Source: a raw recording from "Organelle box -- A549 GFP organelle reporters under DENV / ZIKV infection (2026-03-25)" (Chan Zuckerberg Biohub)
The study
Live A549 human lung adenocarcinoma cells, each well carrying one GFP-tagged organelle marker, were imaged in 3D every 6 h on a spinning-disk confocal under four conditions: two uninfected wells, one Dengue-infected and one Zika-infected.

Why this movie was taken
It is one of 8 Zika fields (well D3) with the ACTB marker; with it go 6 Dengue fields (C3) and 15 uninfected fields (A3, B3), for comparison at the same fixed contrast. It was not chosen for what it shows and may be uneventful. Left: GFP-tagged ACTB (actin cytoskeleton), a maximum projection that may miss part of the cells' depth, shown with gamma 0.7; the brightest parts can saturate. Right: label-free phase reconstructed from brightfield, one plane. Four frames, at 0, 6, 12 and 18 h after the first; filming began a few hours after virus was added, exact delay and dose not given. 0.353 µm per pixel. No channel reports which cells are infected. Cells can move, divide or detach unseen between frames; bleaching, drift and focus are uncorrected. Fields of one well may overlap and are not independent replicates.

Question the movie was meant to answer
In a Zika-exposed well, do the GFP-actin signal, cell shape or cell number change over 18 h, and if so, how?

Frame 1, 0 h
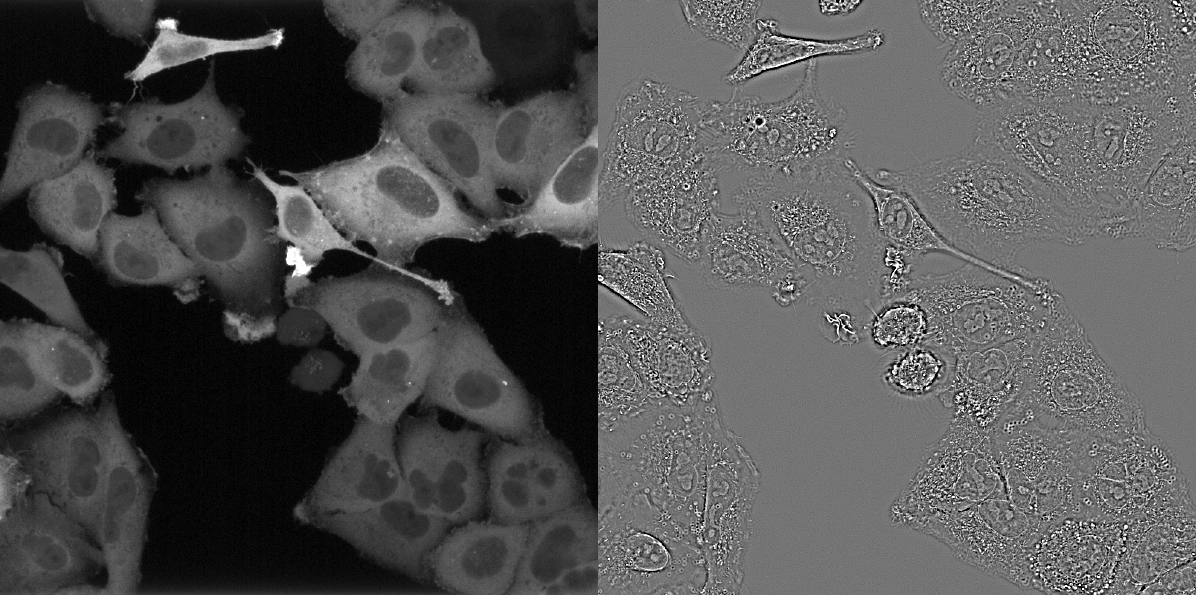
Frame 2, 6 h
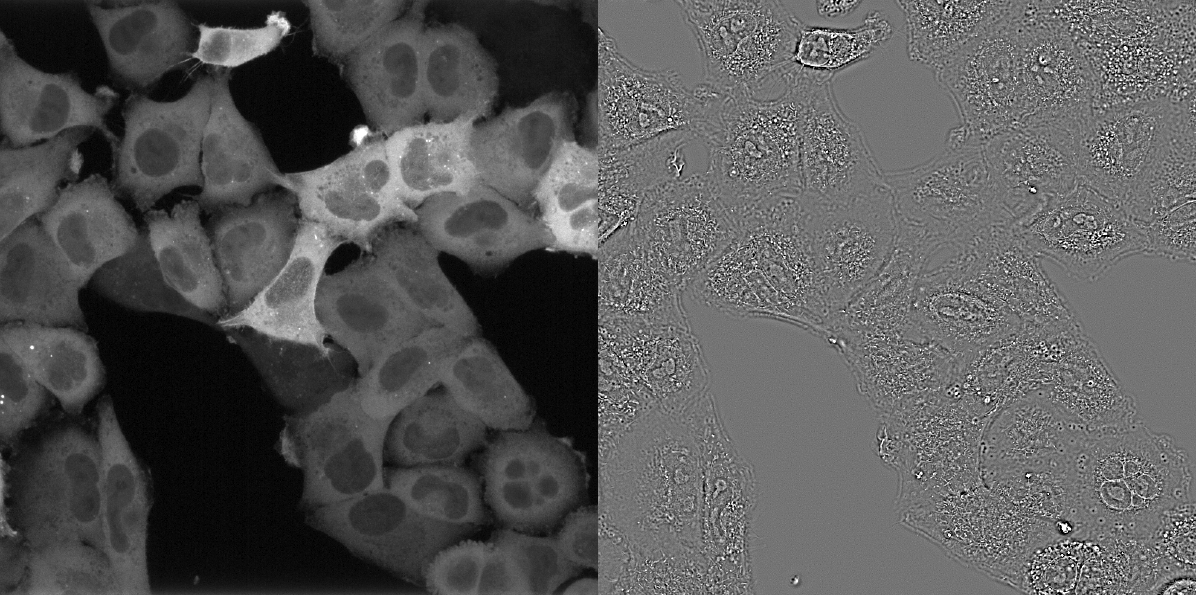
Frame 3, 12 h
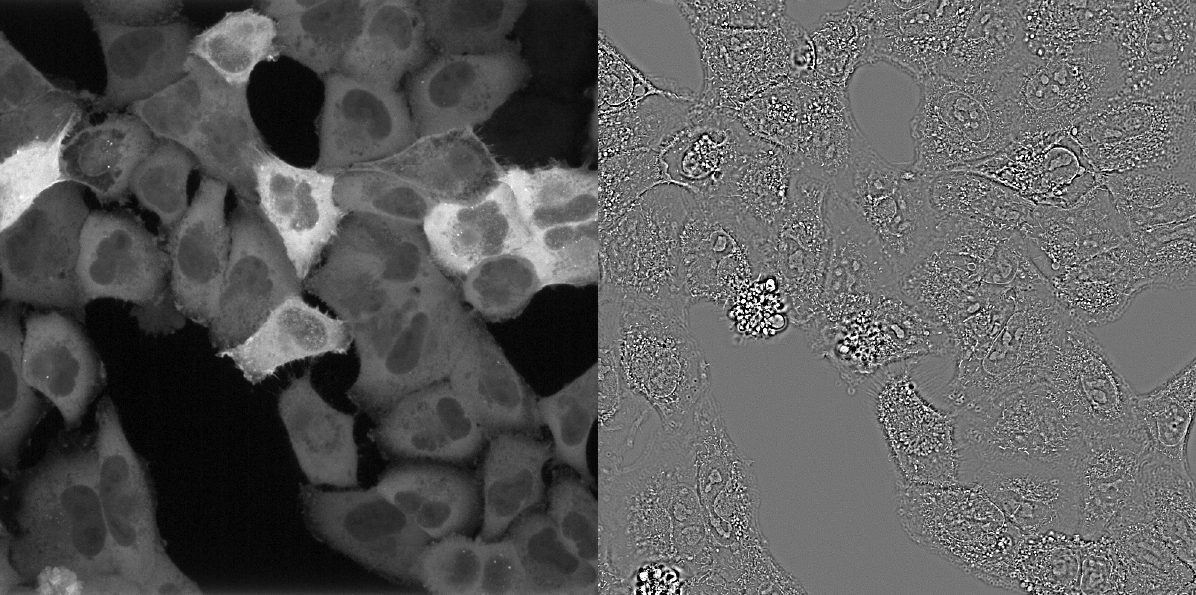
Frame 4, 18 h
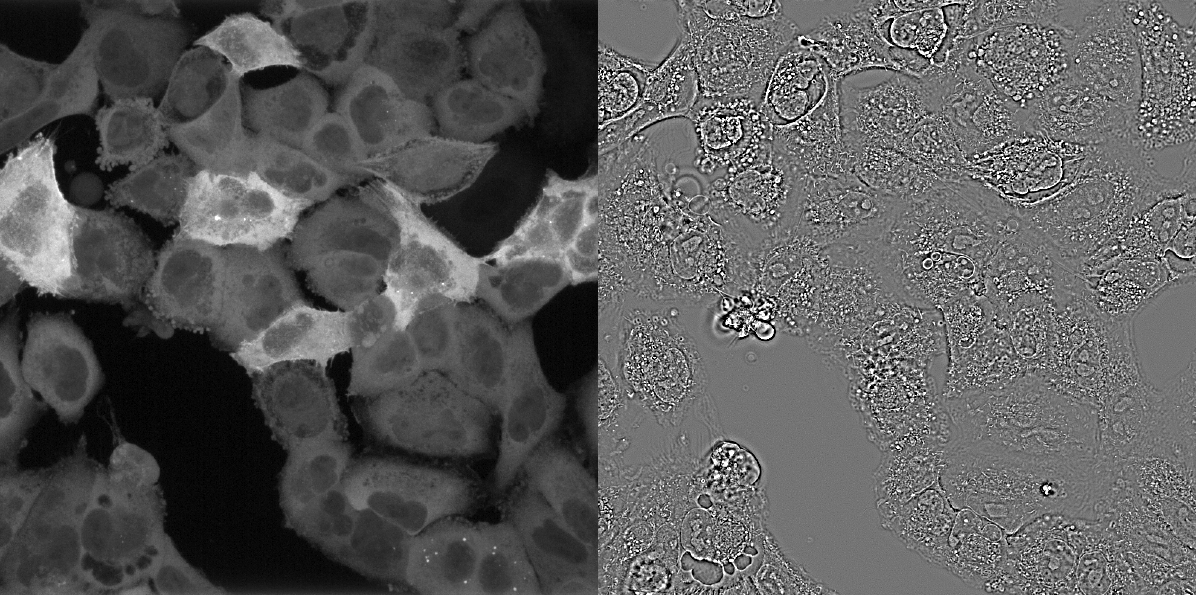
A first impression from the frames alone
Large actin-poor vacuoles in attached cells, with one nucleus curved around a granular body. Frames show: at 18 h one spread cell holds several smooth, round spaces without GFP-actin. Its crescent nucleus wraps around a granular body, and phase shows sharp vacuole outlines. Smaller spaces lie beside nuclei in two cells near the top. My earlier notes record the same in another field of this Zika well and not in three uninfected fields at 18 h. Known: Zika can cause ER-derived vacuolation in other cells. Inference: these could be swollen ER, but macropinosomes, or a phagosome holding the nearby dead cell's remains, would also exclude actin and indent the nucleus. The cell still attached suggests vacuolation precedes lysis.

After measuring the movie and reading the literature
Zika-well cells: granular body, then clear spaces
In the one Zika-exposed well filmed, some still-attached lung cells develop large clear, actin-poor spaces by 18 h, and in 2 of 5 such cells followed back, a round granular body pressed into the nucleus is already seen at 6 and 12 h, which fits a viral replication compartment better than a swallowed dead cell.

What could not be tested comes first: nothing here marks infection, ER or lysosomes, and all Zika fields come from one well. Cause and identity are therefore inferred.

The observation is real. At 18 h the lower-left cell holds smooth spaces that GFP-actin does not fill and phase outlines sharply: linear GFP 0.055-0.083, against 0.110 in the nucleus and 0.007 on bare substrate. None is seen in it at 0, 6 or 12 h. Two cells near the top have similar crescents. Projection can hide or merge structures, but it cannot make holes that one-plane phase also shows.

Such spaces appear at 18 h in 3 of 3 Zika fields and 0 of 2 uninfected fields; the Dengue field has one vacuolated cell, in phase only. Quadrant scores, weakly blinded, were 8 of 12, 0 of 8 and 1 of 4. Three automatic detectors failed on the visible case and were discarded.

Following cells back corrects the phagosome idea. In the lower-left cell a pale zone sits in the nuclear concavity at 6 h, becomes granular at 12 h and is about 11 µm across at 18 h; the neighbouring blob appears only at 18 h, outside it. A ZIKV_3 cell repeats this sequence: granular body against the nucleus at 6 and 12 h, large spaces at 18 h. Of five vacuolated cells followed, these two show body first; one has both at 12 h, one has small spaces at 12 h without a clear body, and one shows no body.

Bent nuclei also occur in uninfected cells, some with granular cytoplasm in the notch, so shape proves nothing. The GFP deficit separates them better: 0.61-0.80 of local level in three Zika cells (six cell-times), 0.85-1.00 in six uninfected cell-times. Those sites were hand-picked and the reference was chosen after seeing the values.

The best reading is late Zika cytopathic effect. Zika viroplasms bend nuclei into bean shapes, in 23% of infected cells at 12 h and 79% at 24 h, and measure 50-300 µm2; this body is near 95 µm2. Zika vacuolation, described as ER-derived and paraptosis-like, is known in other cells. Swollen endosomes or drained cytoplasm after organelle retraction remain possible, especially in ZIKV_3.

The record reports none of this. Both effects are known separately; nearest is PMC8699624. What is left as new is their order in two living A549 cells. The decisive test is ER and NS3 signal with dextran in the same cells through 12-18 h, in replicate Zika wells.

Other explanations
1. Phagosome holding the nearby dead cell. Against: the body is in the concavity at 6 h and grows in place; the neighbouring blob appears only at 18 h, outside it; the ZIKV_3 lower cell shows the same body with no such blob seen in its crop. ~5%.
2. Ordinary centrosome/organelle zone in a bent A549 nucleus. For: seen in uninfected cells. Against: those zones are not GFP-poor to the same degree. ~30% as identity of the body.
3. Macropinosomes or swollen endosomes/lysosomes. Untested; ~25% as identity of the spaces. Small dark spaces already exist at 0 and 6 h in one cell near the top.
4. Organelle retraction leaving thin drained cytoplasm. Plausible for the angular spaces in ZIKV_3 and rims in ZIKV_1, less so for the rounded outlined spaces in the main cell; ~25%.
5. Well effect. Cell cover at 18 h is similar (0.82 and 0.65 uninfected, 0.80 main), but one Zika well cannot exclude it; ~20%.
6. Imaging artefact. The GFP maximum projection could hide spaces or merge overlapping cells, so counts are lower bounds and overlap could mimic a body; it cannot create holes, and one-plane phase outlines the same spaces independently. 6 h sampling cannot time events within an interval. Saturation under 0.3% of pixels in every frame. ~3%.

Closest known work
Nearest: PMC8699624 (opened, passages): Zika viroplasm beside a concave bean-shaped nucleus, 23% of infected cells at 12 h and 79% at 24 h. Same: body, bent nucleus, timing. Differs: viral markers; 'vacuol' returned no passage.
PMC10754076 (opened, passages): live imaging of ER clusters converging into perinuclear compartments of 50-300 µm2. Same: growth beside the nucleus, size. Differs: ER marker; no vacuole passage returned.
PMC13517270 (opened, passages): toroidal compartment next to the nucleus in SNB-19/HEK293T; NS3 alone gives a similar structure.
PMC7508361 (opened, passages): Zika myoblasts, strong vacuolation, nuclear alterations, called paraptosis, 48 h. Differs: cell type, EM, later.
PMC9555206 (opened, passages): vacuoles in neural progenitors; cites HeLa, fibroblasts, astrocytes.
PMC9431523 (opened, passages): Zika effect in A549 by impedance and light microscopy; no vacuole passage returned.
PMC5470047 (Monel 2017; not in the open collection; known only via): massive vacuolation and paraptosis-like death.
PMC7697661 (abstract only): vacuoles in neural progenitors.
Left as new: at most the order, body then spaces, in two live A549 cells.

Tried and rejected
Three automatic vacuole detectors missed the visible control or picked nuclei and cell gaps; their counts, which do not separate Zika from uninfected, say nothing either way. The ROI threshold at 0-12 h returned nuclei and cell-free areas, so absence before 18 h rests on viewing. Dark phase interior as a vacuole sign was wrong: 120.6 against background 116. In a check several 'cytoplasm' boxes fell on nuclei, so zone/cytoplasm ratios (Zika 0.57-1.03, uninfected 0.85-1.39) were dropped for the local 80th percentile, a choice made after seeing the result. Nuclear shape alone was rejected as an infection sign. ZIKV_1 at 12 h is dim/out of focus, not used. Two papers unavailable.

